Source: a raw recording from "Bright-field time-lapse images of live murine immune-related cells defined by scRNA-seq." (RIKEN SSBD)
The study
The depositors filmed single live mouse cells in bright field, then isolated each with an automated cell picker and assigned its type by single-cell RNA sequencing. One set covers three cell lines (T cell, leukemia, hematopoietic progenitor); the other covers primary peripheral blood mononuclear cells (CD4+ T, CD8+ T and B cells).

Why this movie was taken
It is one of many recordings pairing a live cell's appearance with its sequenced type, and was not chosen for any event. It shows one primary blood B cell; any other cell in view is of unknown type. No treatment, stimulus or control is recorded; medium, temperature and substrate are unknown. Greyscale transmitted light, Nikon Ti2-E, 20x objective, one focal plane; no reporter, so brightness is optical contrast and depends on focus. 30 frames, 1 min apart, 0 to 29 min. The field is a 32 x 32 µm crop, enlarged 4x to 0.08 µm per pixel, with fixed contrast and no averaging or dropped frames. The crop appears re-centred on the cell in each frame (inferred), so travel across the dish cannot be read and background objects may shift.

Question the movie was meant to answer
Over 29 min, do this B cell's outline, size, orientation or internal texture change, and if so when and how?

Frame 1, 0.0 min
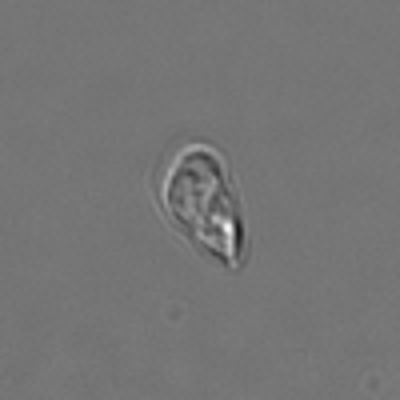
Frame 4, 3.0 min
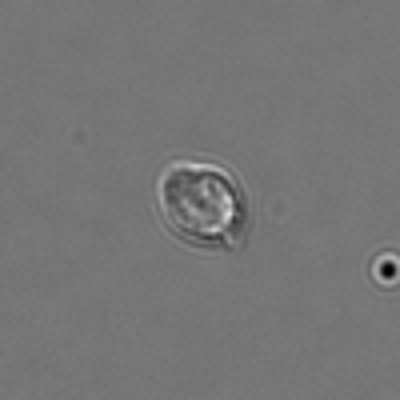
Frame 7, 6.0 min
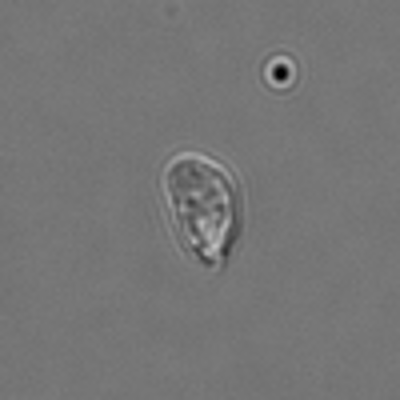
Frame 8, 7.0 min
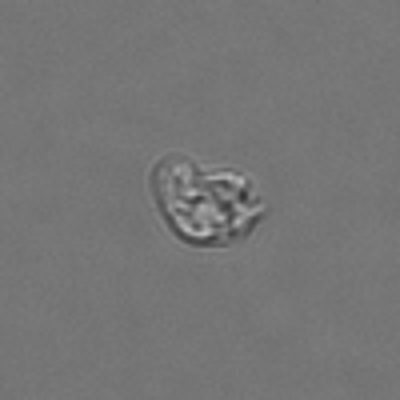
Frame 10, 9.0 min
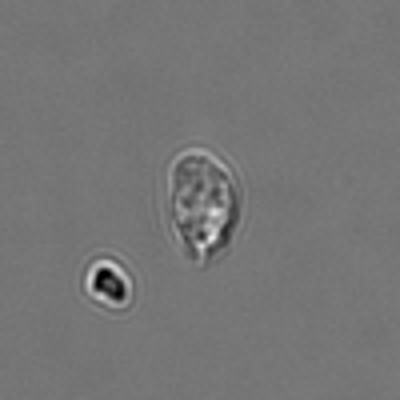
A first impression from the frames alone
The travel may not be relative to the dish: the reference marks could be fixed to the camera or optics. Frames: the specks and dark bead keep their mutual spacing to within a few tenths of a micrometre. Their look barely changes from frame to frame, and the compact object keeps its tilt. The notes read this as marks stuck to the dish. Inference: dust on the camera or optics, and fixed-pattern texture, would also stay rigid. They would pass a re-centred cell if the plate or stage drifted. That would account for a nearly constant heading and for same-plate cells heading within about 30 degrees (summary). It would also remove the puzzle of a narrow end that leads, because the point could then be an ordinary uropod and the cell's true travel would be unknown. Against it: the six-minute stop and uneven steps need an irregular drift, and the bead and compact object look sharper than typical sensor dust. If the marks are on the dish, about 180 µm of nearly straight travel by an apparently unstimulated B cell is itself unusual and needs a cue or flow.

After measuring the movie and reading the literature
The B cell really moved across its dish
The specks this B cell passes are debris in the dish, not dirt on the camera, and wherever they are in view they hold still to about half a micrometre while the cell travels tens of micrometres.

The question was whether this B cell's 183 µm journey is real, or whether the stage drifted while the crop followed the cell past dust fixed to the camera. The decisive test, the uncropped field, cannot be run. About two thirds of the path, including the stop, has only the background grain as reference.

The geometry is mostly right. In 29 of 29 frame pairs the grain shows one clear displacement, and specks and bead follow it to within about a pixel. One detail is wrong: the compact object turns by about 20 degrees between frames, against 3 degrees in an unrotated control cut by the same crop edges. Dust on a sensor cannot do that.

The interpretation fails for the marks. A CD8+ T-cell recording from the same plate, plate6_53, crossed the same patch of grain (r 0.69, z 101; the other 20 pairs reach at most 22.4). There, 3 of 3 testable marks from the B-cell movie are missing. The marks therefore are not on the camera, while the grain probably belongs to the optics. A speck and the bead also jitter by the same small vector against the grain at frames 5-6, once.

This limits drift. In three plate-6 movies, 9 of 9 linked marks stay within 0.5 µm of their grain position while the cells travel 4-27 µm, although linking favoured steady marks. In this movie, marks cover about 34 µm of travel in frames 1-7, 18 µm in 9-11 and 4 µm in 12-13. There, stage drift is not the explanation. Elsewhere, steadiness is inferred.

Evidence against a neat two-layer picture: grain offsets between the two movies fall on two neighbouring pixels, 13 and 10 of 23, so sensor locking is not exact; accumulated rounding may explain it.

Could processing have caused this? Re-centring makes debris slide through the view, but cannot make debris rotate or vanish from matching grain. Fourfold enlargement was undone by averaging to native pixels; no frames were averaged or dropped by the record.

What carries the cell is untested. Six of seven cells travel and 6 of 6 head into one camera quadrant (p 0.001), but only the three plate-6 cells have a dish reference, so the wider pattern could include stage drift. Flow, tilt and crawling cannot be separated; medium and substrate are unrecorded. The narrow-end puzzle is also unsettled.

Separating stage jitter from cell motion is a known problem (PMC11355451). No paper on this dataset was found. What remains is a methods point: travel can be recovered from these crops using grain and debris together.

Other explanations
A. Marks are camera dust and the stage drifted. For: one near-rigid pattern, straight heading. Against: checks as above. 0.03 where marks are in view; about 0.1 for some unmarked part.
B. Grain and marks are both on the dish. For: inexact grain offset. Against: grain recurs without 3 of 3 marks; a two-mark jitter event. Travel would then need another reference, since both layers would drift with the stage. 0.04.
C. Real but passive travel (convection, tilt, residual flow). For: all 6 of 6 moving cells head into one quadrant of the camera frame (14-88 degrees, Monte Carlo p 0.001). But only 3 of these 6 (all plate 6: 61, 69, 88 degrees) have a dish reference; for the other 3 a stage drift could contribute, and movies may not be independent. Against: uneven steps, near-stop, polarised shapes, settled debris staying put. About 0.45 for at least a contribution.
D. Real active crawling, with or without a shared cue. About 0.35.
C and D cannot be separated here. Narrow-end puzzle: a crude tip test gives 0.48 of 23 steps tip-first in main, no consistent lead; but tip-leading fractions vary from 0.12 to 0.83 between movies, so it settles nothing.

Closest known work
Nearest opened: PMC11355451 (passages), stage relocation in multi-sample bright-field time-lapse causes jitter and drift to be separated from cell motion. Same problem; it aligns frames of whole samples, and in the passages read does not use an optics-fixed layer plus dish debris in re-centred crops. What is left as new is only that check on this dataset, a methods detail. PMC11081631 (opened at passages): an automated imaging and picking system, 20x objective; pigment cells. PMC10651737 (opened at passages): leukocytes including marginal zone B cells migrate against shear flow on ICAM-1; flow and substrate are unrecorded here. PMC11520405 (abstract only): immune-cell velocities above 10 µm/min, phase contrast.

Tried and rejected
Grain offset as proof of sensor locking: not a clean integer. Automatic linking first found few tracks; repeated with targeted fits and in all 7 movies. Mark shift for plate6_53 f3-f4 failed close to the cell (14 px), and its f4 fit was about 7 px off; both discarded as contaminated by the cell. Mosaics of the other 20 pairs found no overlap. Same-frame step correlations (-0.36 to 0.37) and main's stop while plate6_53 moves cannot settle drift because simultaneity is unrecorded. High-gain views saturated. B-cell motility search gave nothing comparable.

